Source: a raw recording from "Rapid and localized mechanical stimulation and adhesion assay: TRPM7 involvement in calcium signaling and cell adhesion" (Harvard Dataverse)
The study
The authors vibrate the soft gel beside human umbilical vein endothelial cells (HUVECs) with a glass probe and measure intracellular calcium. One series varies the gel coating; the other compares siRNA against the ion channel TRPM7 with non-targeting siRNA.

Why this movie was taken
It is one of many single-field recordings, here from the non-targeting siRNA control group (siRNA 2 days earlier), on fibronectin-coated 20 kPa polyacrylamide at 37 C. Left: DIC. Right: same field, YPet/ECFP ratio of the Cameleon calcium sensor (higher = more calcium), log colour scale: blue <=1.5, cyan 2.0, green 2.7, yellow 3.7, red >=5. Brightness follows sensor fluorescence; colour in dim areas is unreliable. 40x widefield; pixel size about 0.4 µm (inferred). 32 unevenly spaced frames, 0-734 s: every 30 s for frames 1-6 (0-150 s), every 6-9 s for frames 7-19 (265-344 s), then every 30 s. The stimulus falls in the pause between frames 6 and 7: the probe is set about 6 µm from the cell edge, briefly vibrated (about 207 Hz) and lifted. Vibration is not filmed and probe position is not logged. Fluorescence was smoothed and background-subtracted; no bleach or drift correction.

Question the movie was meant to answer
Does the cell's calcium ratio differ before and after the vibration, and if so where, when and for how long?

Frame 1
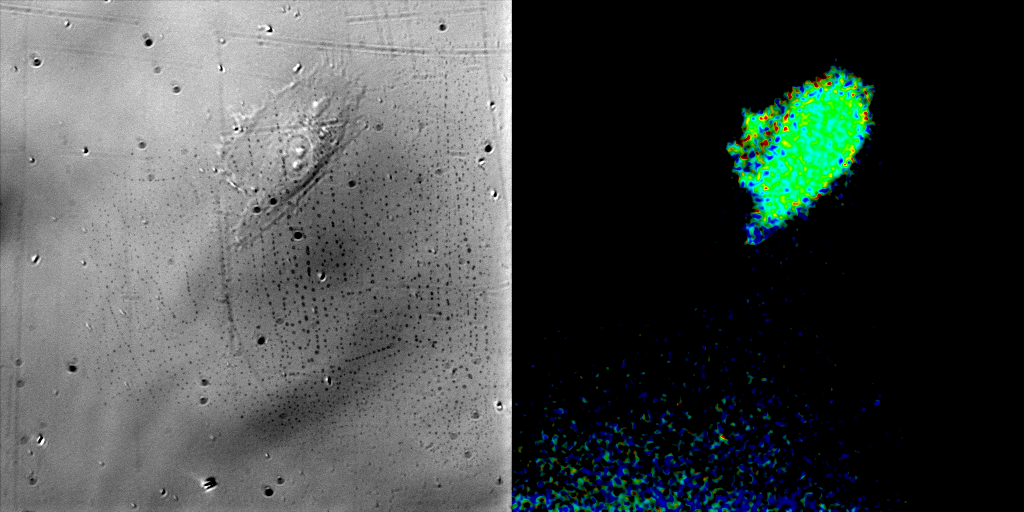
A single HUVEC sits on a fibronectin-coated gel with no neighbour touching it, so any calcium response should be its own rather than relayed through cell contacts. In endothelial cells generally, integrins grip fibronectin and connect it to contractile actomyosin, so gel movement can pull on the cytoskeleton and membrane. That pull can open calcium-permeable channels, TRPM7 being the candidate here, and calcium can also be released from the ER through IP3 receptors. Pumps in the plasma membrane and ER normally return calcium to its low resting level. Non-targeting siRNA should leave TRPM7 in place, making this cell a reference for the knockdown. Cameleon reports calcium because calcium-bound calmodulin folds the sensor and raises FRET from ECFP to YPet.

Before stimulation, the cell is well spread and polarised: a nucleus with two prominent nucleoli lies beside clustered granules, probably organelles, and a broad thin lamella spreads away from it. Parallel cables along the long straight edge are probably stress fibres, suggesting that the cell is already under tension. The ratio is fairly even across the cell body at roughly 2.0-2.7, consistent with resting calcium and no local hotspot. Extreme values in the thin margin reflect too little sensor signal, not calcium microdomains. One frame cannot establish that this baseline is steady.

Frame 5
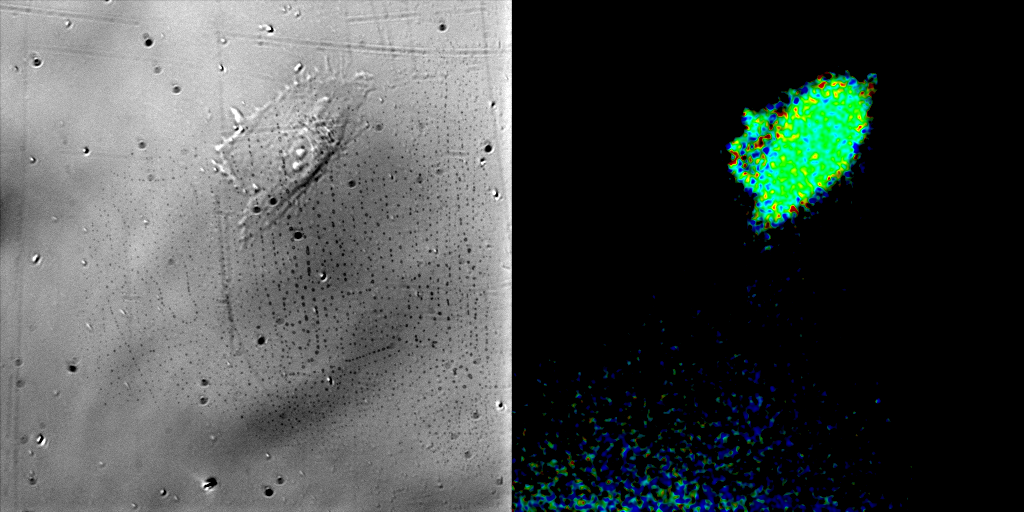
The HUVEC holds its calcium near rest while its edge keeps remodelling, so calcium entry and release are probably balanced by pumping. The cell body stays at a ratio near 2.45 in all five frames, with no wave or lasting hotspot. The last frame is slightly more speckled toward high values, but this is scattered and close to flicker, so it is not evidence of a calcium rise. By the recording schedule these frames cover about 120 s, all before vibration, which supports a steady baseline.

The lamella margin raises a small ruffle opposite the straight edge from the second frame, and its rim looks more scalloped by the last. A second ruffle forms at the pole opposite the tail, and by the last frame thin cytoplasm carries a trace of sensor there. The pointed tail narrows and draws in by roughly 3 µm, gradually from about the third frame, with fine strands beside it that are probably retraction fibres. Actin assembly and myosin pulling probably drive these changes, so the cell may be shifting its weight away from the tail. Such spontaneous motility means later edge movement alone cannot be credited to the probe.

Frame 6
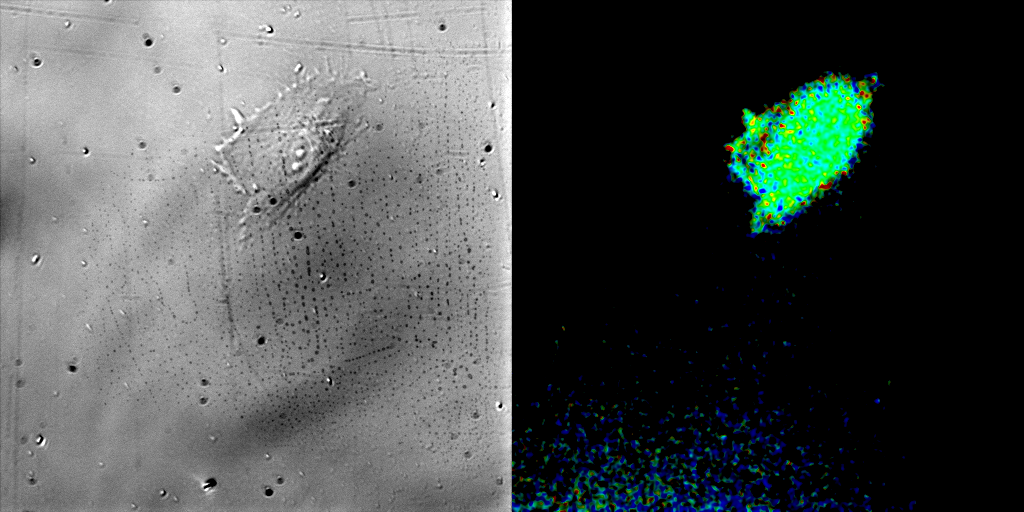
The HUVEC is still at resting calcium, with leak and pumping apparently balanced across the cell. The cell body stays near 2.4, and no wave spreads through it. The scattered high values of the previous frame have thinned out, which supports reading them as flicker rather than an early calcium rise. The few extreme spots left sit mostly in the thin lamella and rim, where sensor signal is weak.

The edge changes only slightly. The lamella rim looks a little spikier and the ruffle at the pole opposite the tail refolds, probably from small actin-driven protrusions and retractions, while the tail does not visibly draw in further and the straight, cable-lined edge holds its position, so the cell remains anchored.

By the recording schedule this is the sixth and last frame before vibration, at about 150 s, completing a steady baseline. Imaging resumes at 265 s, so a brief calcium spike during the stimulus could rise and partly decay unseen.

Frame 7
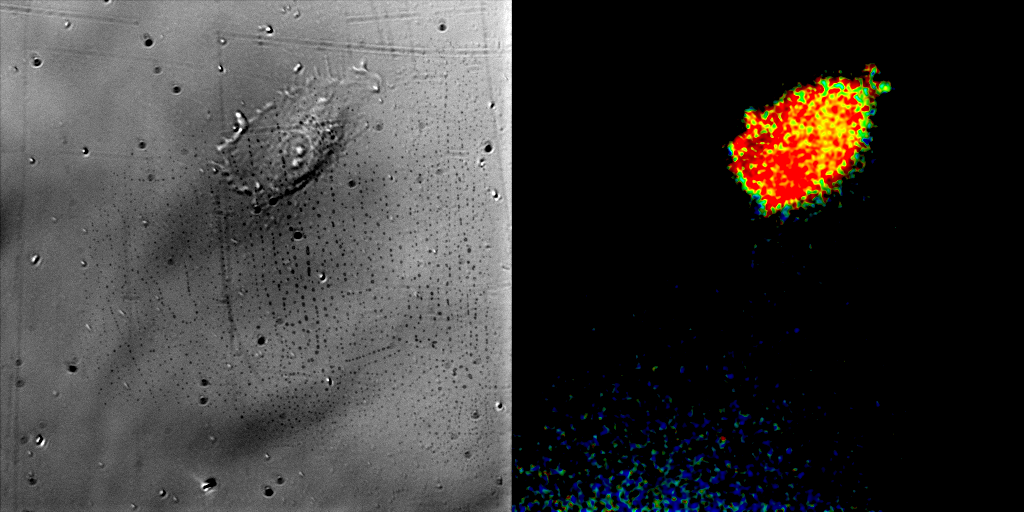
The HUVEC now carries a strong, cell-wide calcium load, so influx, store release or both have outrun its pumps. By the recording schedule this is the first frame after vibration, at 265 s. The body has risen from about 2.4 to about 4.4, far beyond baseline flicker. Calcium grades from the tail and lamella side, at or near the scale limit of 5, to about 4.2 toward the opposite end, and the gradient runs through the well-labelled body, so weak signal in the thin lamella does not explain it. In earlier HUVEC vibration experiments such cell-wide rises needed outside calcium and phospholipase C with ER stores, and calcium rose more nearer the probe [PMC3203865]. The tail side was therefore probably nearer the probe here, although uneven clearance could also leave a gradient. The onset was missed, and nothing here tests TRPM7 or ER release.

The tail has drawn in sharply, by roughly 9 µm, and the thin strip along the straight edge has gone with it. At the opposite pole the ruffle already present before the pause has grown and curled. Calcium-calmodulin activation of myosin light-chain kinase probably favours such contraction, but gel movement may have freed the tail directly, and a slower retraction was already under way.

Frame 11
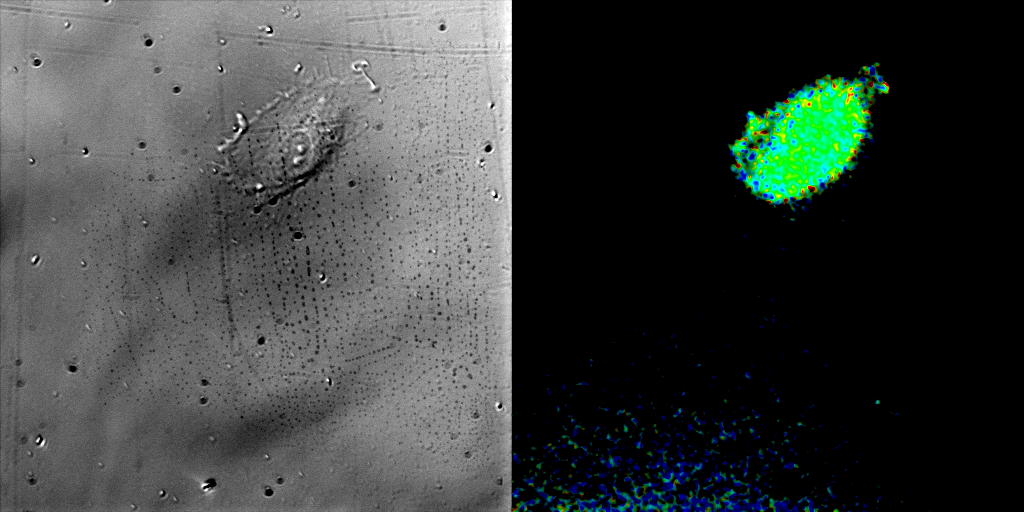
The HUVEC clears most of its calcium load within seconds, so entry and release must have fallen below what its pumps can remove. By the recording schedule these five frames span 24 s (265-289 s). The steepest drop comes first: the cell body falls from about 4.4 to 3.2 in 6 s, then settles through 2.8 and 2.6 to about 2.5, within a few per cent of baseline. The ratio's excess over rest roughly halves with each frame.

Plasma-membrane and ER pumps probably drive this recovery, working fastest while calcium is high. The tail and lamella side started highest, yet by the second frame it is almost level with the rest of the body, so that side clears at least as fast and entry does not visibly linger there; diffusion probably helps to even it out. The transient shows that the membrane still holds its gradient, arguing against lasting rupture, but it does not identify the source of calcium.

The curled ruffle at the opposite end keeps reshaping as calcium falls, rolling up into a folded head on a strand, so its remodelling does not require sustained high calcium.

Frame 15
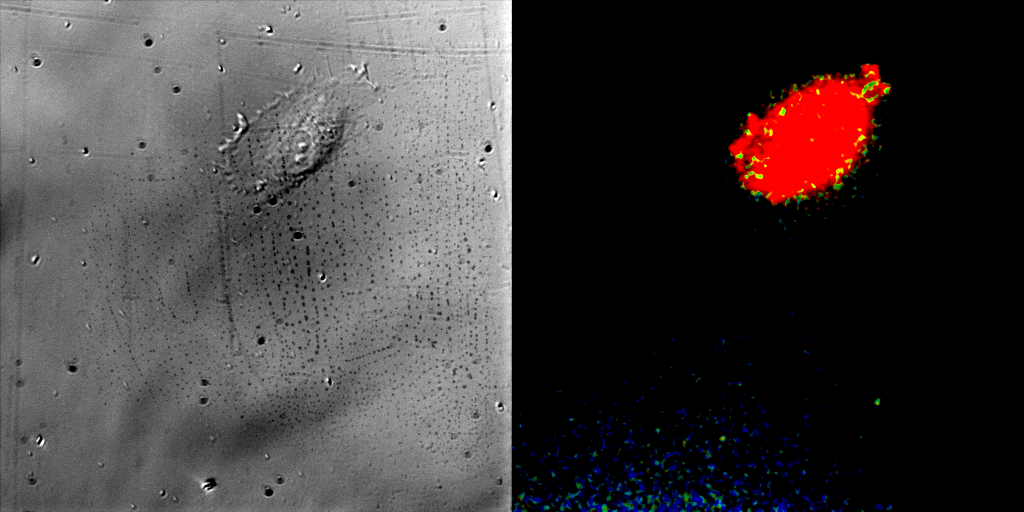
The HUVEC fires a second, larger visible calcium rise, this time caught near onset as a wave, so the recovery noted earlier was only a pause between two rises. By the recording schedule it starts between 289 and 298 s and fills the whole body to the scale limit by 310 s, so it builds in about 12-21 s. The tail and lamella side reaches about 5 first, while the opposite end is only near 2.9, slightly above its 2.5 a few seconds earlier. Over the next 6 s the raised zone crosses more than 30 µm of cell, an apparent speed of at least 5 µm/s. The cell body stays saturated in the last two frames, hiding the true peak.

The wave starts on the side that was highest in the first frame after vibration, which suggests a sensitive site there. Probably local entry or release triggered neighbouring IP3 receptors, with calcium-induced release carrying the wave through the ER. Spreading channel entry, TRPM7 included, or a delayed membrane leak could also contribute. The probe had been lifted before imaging resumed, so this is either a delayed response or a spontaneous oscillation.

The curled ruffle reshapes further and the straight edge near the tail thins and starts to pull off toward the nucleus, but the cell stays spread, so any contraction this calcium may drive has not visibly rounded it.

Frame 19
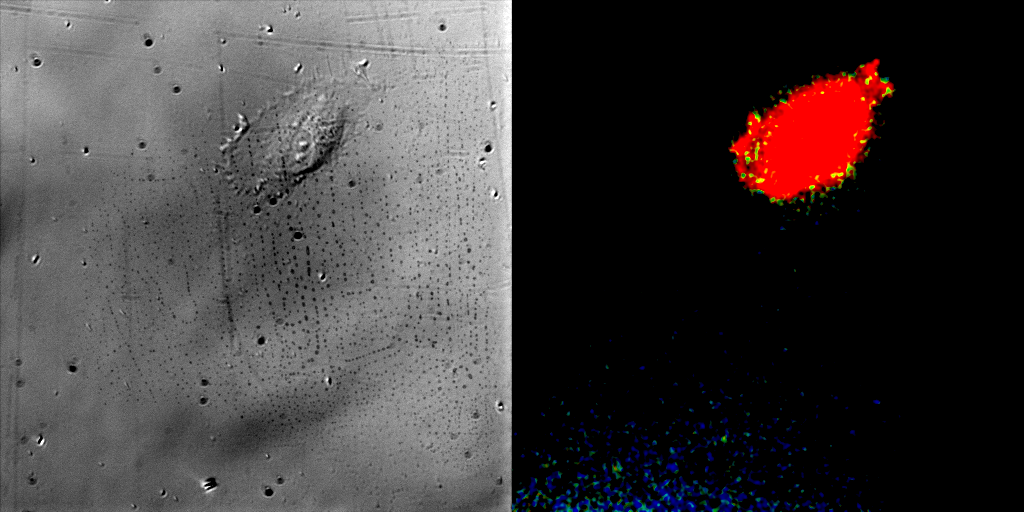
The HUVEC holds a sustained, cell-wide calcium load instead of clearing it as it did after the first rise. The body reads 5 or more in all five frames, about 27 s ending at 344 s by the recording schedule. Entry or release must therefore keep pace with pumping, although the capped scale could hide a slow rise, fall or oscillation. Lower flecks shift around the thin rim, where signal is weak, so they do not mark local clearance.

ER stores alone are limited, so a lasting plateau probably includes calcium entry, through store-operated channels, TRPM7 or a membrane leak. This weakens my earlier argument against lasting rupture, since a delayed leak could look like this; the retained sensor signal argues only against gross lysis.

The curled ruffle folds into a more compact, pointed shape, and along the tail side the straight edge draws off toward the nucleus, leaving a beaded strand on the gel. This probably reflects actomyosin contraction while calcium is high. The cell stays spread without obvious blebbing, so the high calcium has not yet caused visible collapse.

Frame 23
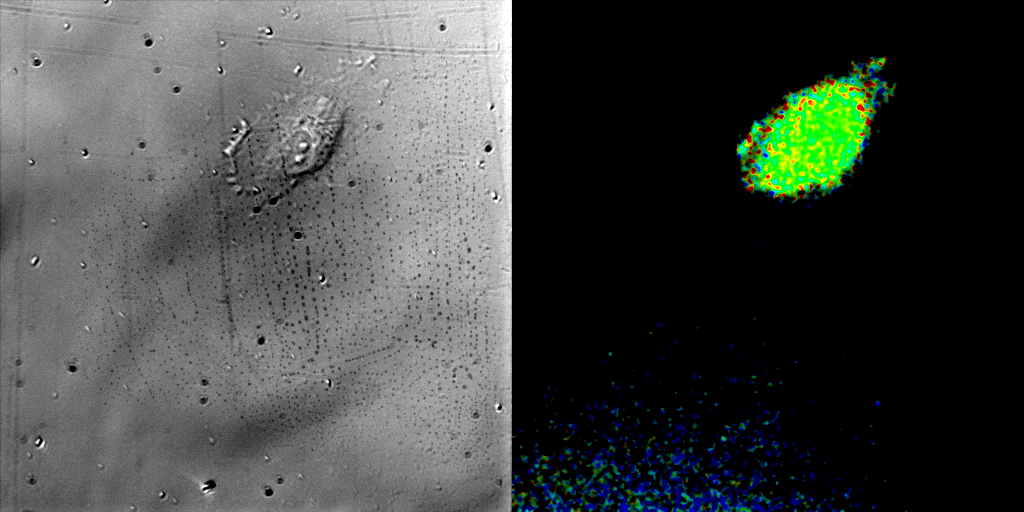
The HUVEC ends its calcium plateau and pumps most of the load out in about 90 s (374 to 464 s by the recording schedule). The body is still capped at 5 or more at 374 s, so the plateau has lasted at least a minute. Patches below 5 appear by 404 s, the steepest visible drop brings the body to about 3.4 by 434 s, and it reaches about 2.9 at the end, still roughly a fifth above baseline. It falls almost everywhere together, with no clearance wave, so entry probably shut off cell-wide while plasma-membrane and ER pumps kept working. The cap hides any earlier decline.

Recovery takes longer than after the first rise, perhaps because of a larger load or slowly closing channels. It argues against a persistent leak, which I had reopened as a possibility, though a resealed wound remains plausible.

The lamella rim thickens into a folded, beaded ridge and begins to move inward, by about 2 µm, and the nuclear region looks more sharply raised, probably reflecting ruffling and actomyosin contraction, though focus may contribute. The cell remains attached as calcium falls.

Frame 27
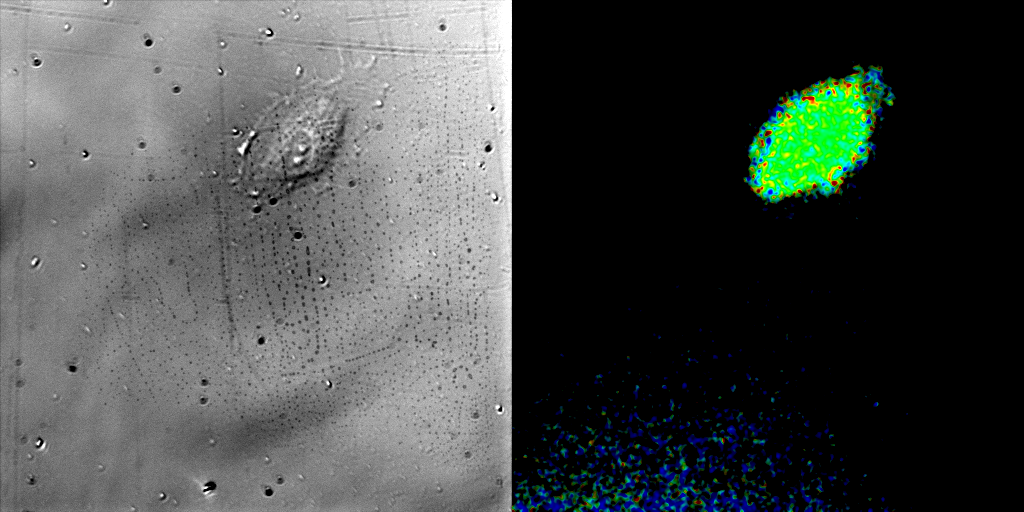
The HUVEC finishes clearing most of its second calcium load and then stays near rest, so pumping again nearly balances entry and leak. By the recording schedule this covers about 464-584 s. The cell body holds near 2.9 until 494 s, eases to about 2.8 at 524 s and settles near 2.65 by 554 s. That is still about 8% above the pre-stimulus 2.45, more than baseline flicker, so a small load may persist, although uncorrected bleaching could also shift the ratio. No new wave or lasting hotspot appears, which argues against regular oscillation over these two minutes and strengthens the case against a persistent leak. Extreme values remain confined to the weak-signal rim.

The cell keeps contracting while its calcium falls and levels off. The beaded lamella ridge creeps inward by about 3-5 µm and becomes less extensive, and the pole near the old curled ruffle thins and loses some sensor signal by the last frame. A scooped edge hangs there between anchored points, with thin strands that are probably retraction fibres. Myosin activity, perhaps prolonged by Rho kinase, could outlast the calcium signal, although spontaneous retraction remains possible. The cell is still attached, with no obvious blebbing.

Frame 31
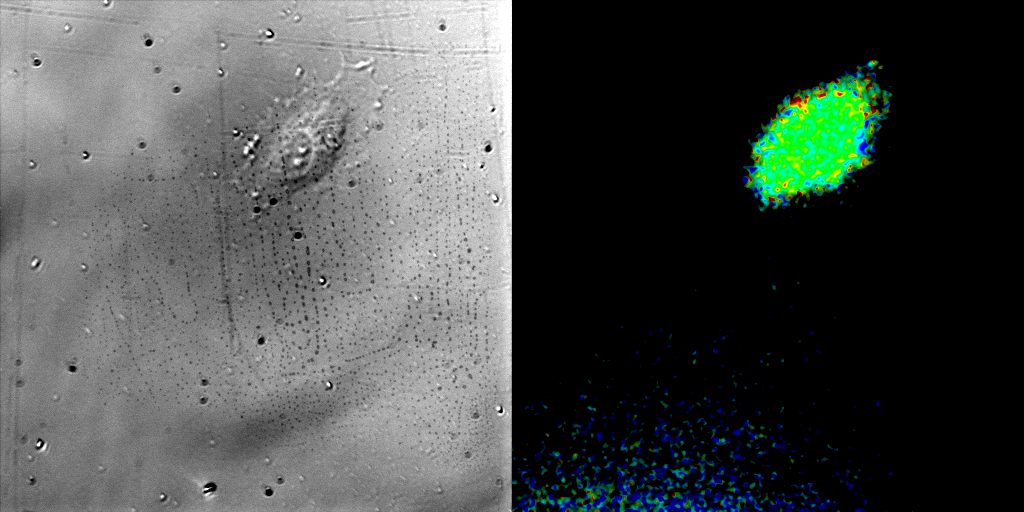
The HUVEC holds its calcium near rest through this stretch (about 584-704 s by the recording schedule), so pumping still balances entry and leak. The cell body stays at about 2.6 without a wave or lasting hotspot, still slightly above its pre-stimulus 2.45 and drifting down only marginally. With no third rise for roughly four minutes after the plateau cleared, a finite response to the disturbance looks more likely than regular oscillation, though a slow spontaneous rhythm is not excluded.

The membrane keeps remodelling at resting calcium. The folded lamella ridge breaks into separate rounded beads, probably as actin folds collapse into small blebs or vesicles. At the opposite pole a fresh fold swells at the site of the old ruffle, held out on a thin veil whose scooped edges run back to the body. Sensor there brightens at 674 s and dims again, and faint signal still bridges it to the body, so it is probably a thin cell extension rather than cytoplasm left behind. The main body barely shrinks, so contraction has largely slowed and the cell remains attached.

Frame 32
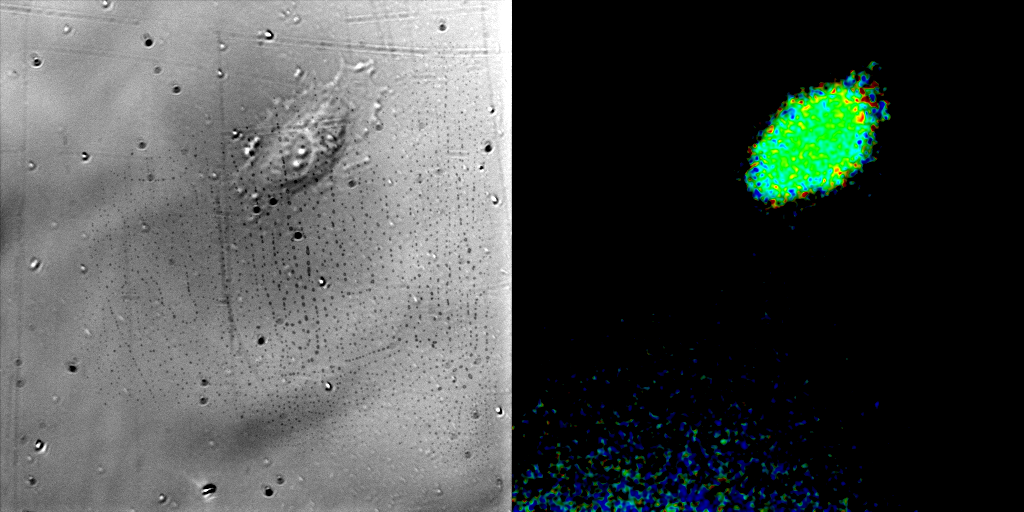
The HUVEC ends the recording close to resting calcium, with its pumps still matching entry and leak. The cell body reads about 2.6, within flicker of the previous frame and about 5% above its pre-stimulus level, and the extreme values remain in the weak-signal rim.

The cell's outline barely changes, so contraction has largely stopped. Fine strands around the nuclear end and rim stand out more, though a small focus shift could explain this. The fold at the old ruffle persists with fainter sensor signal that still joins the body, so the pole probably remains a thin, connected extension.

Overall, calcium was raised cell-wide when imaging resumed, nearly recovered within about 25 s, rose again as a wave from the lamella and tail side, stayed high for at least a minute and settled near baseline by roughly 550 s. With TRPM7 presumably intact, this fits a finite mechanical response, but one cell without a knockdown or unstimulated comparison cannot show that TRPM7 carried it, or that vibration triggered the second rise.

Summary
This single HUVEC rests with calcium leak balanced by membrane and ER pumps. In earlier HUVEC vibration experiments, cell-wide rises needed outside calcium entering through stretch-sensitive channels, then phospholipase C and ER release [PMC3203865].

By the recording schedule (mid-movie frame labels differ), the cell body stayed at a ratio near 2.45 from 0 to 150 s while its edge ruffled and its tail slowly drew in. At 265 s, the first frame after vibration, calcium was about 4.4 across the cell and the tail had retracted roughly 9 µm more. Calcium nearly recovered by 289 s, so pumps and membrane barrier still worked. A second rise then spread from the lamella and tail side at 5 µm/s or more, saturating the scale by 310 s and staying there through 374 s. Calcium entry probably sustained it. The cell cleared this load to about 2.9 by 464-494 s and 2.65 by about 550 s, ending at 2.6 at 734 s, slightly above its starting level. The tail and lamella drew in, probably by actomyosin contraction, but the cell stayed attached.

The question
Yes, the ratio differs before and after vibration. The movie answers the question partly: clearly for the difference, less so for origin and cause. Frames 1-6 show a steady baseline and frame 7 a cell-wide rise, higher over the lamella and tail side. Frames 8-11 show near-recovery, frames 12-14 the second wave starting on that same side, capped frames continue to 20, and frames 21-26 show clearance. Calcium was raised for most of 265 to about 550 s. The first onset fell in the gap, and the capped scale hides the peak. Three other non-targeting recordings also showed a rise after the pause, two cell-wide and one local, but none repeated this large second wave; two TRPM7-siRNA recordings showed no cell-wide jump. So few cells, without a sham control, cannot prove vibration caused either rise, or involve TRPM7.

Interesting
1. The second rise was larger and longer than the first, and began on the side where the first was highest, which then cleared as fast as the rest. This could mean a sensitive entry or release site, probably on the side nearer the probe, a delayed wound that resealed, or slow oscillation. I am confident of the sequence, not the cause. Filming through stimulation with logged probe position, sham controls, calcium-free medium, IP3-receptor block and a membrane-impermeant dye would separate these.

2. The lamella started to retract late in the plateau and kept retracting after most calcium was cleared, about 7 µm in all by 614 s. Rho kinase may prolong contraction, but the tail was retracting before vibration. I am fairly sure of the retraction and unsure of its link to calcium. Rho-kinase or myosin inhibition with traction force microscopy, against unstimulated cells, would test it.

3. The pole opposite the tail raised a ruffle before vibration and kept folding and rebuilding it at resting and at high calcium alike. It may be a spontaneous protrusive front that needs no calcium rise. My confidence is moderate, given one cell and weak signal there. A membrane dye and an actin marker, with and without stimulation, would test it.

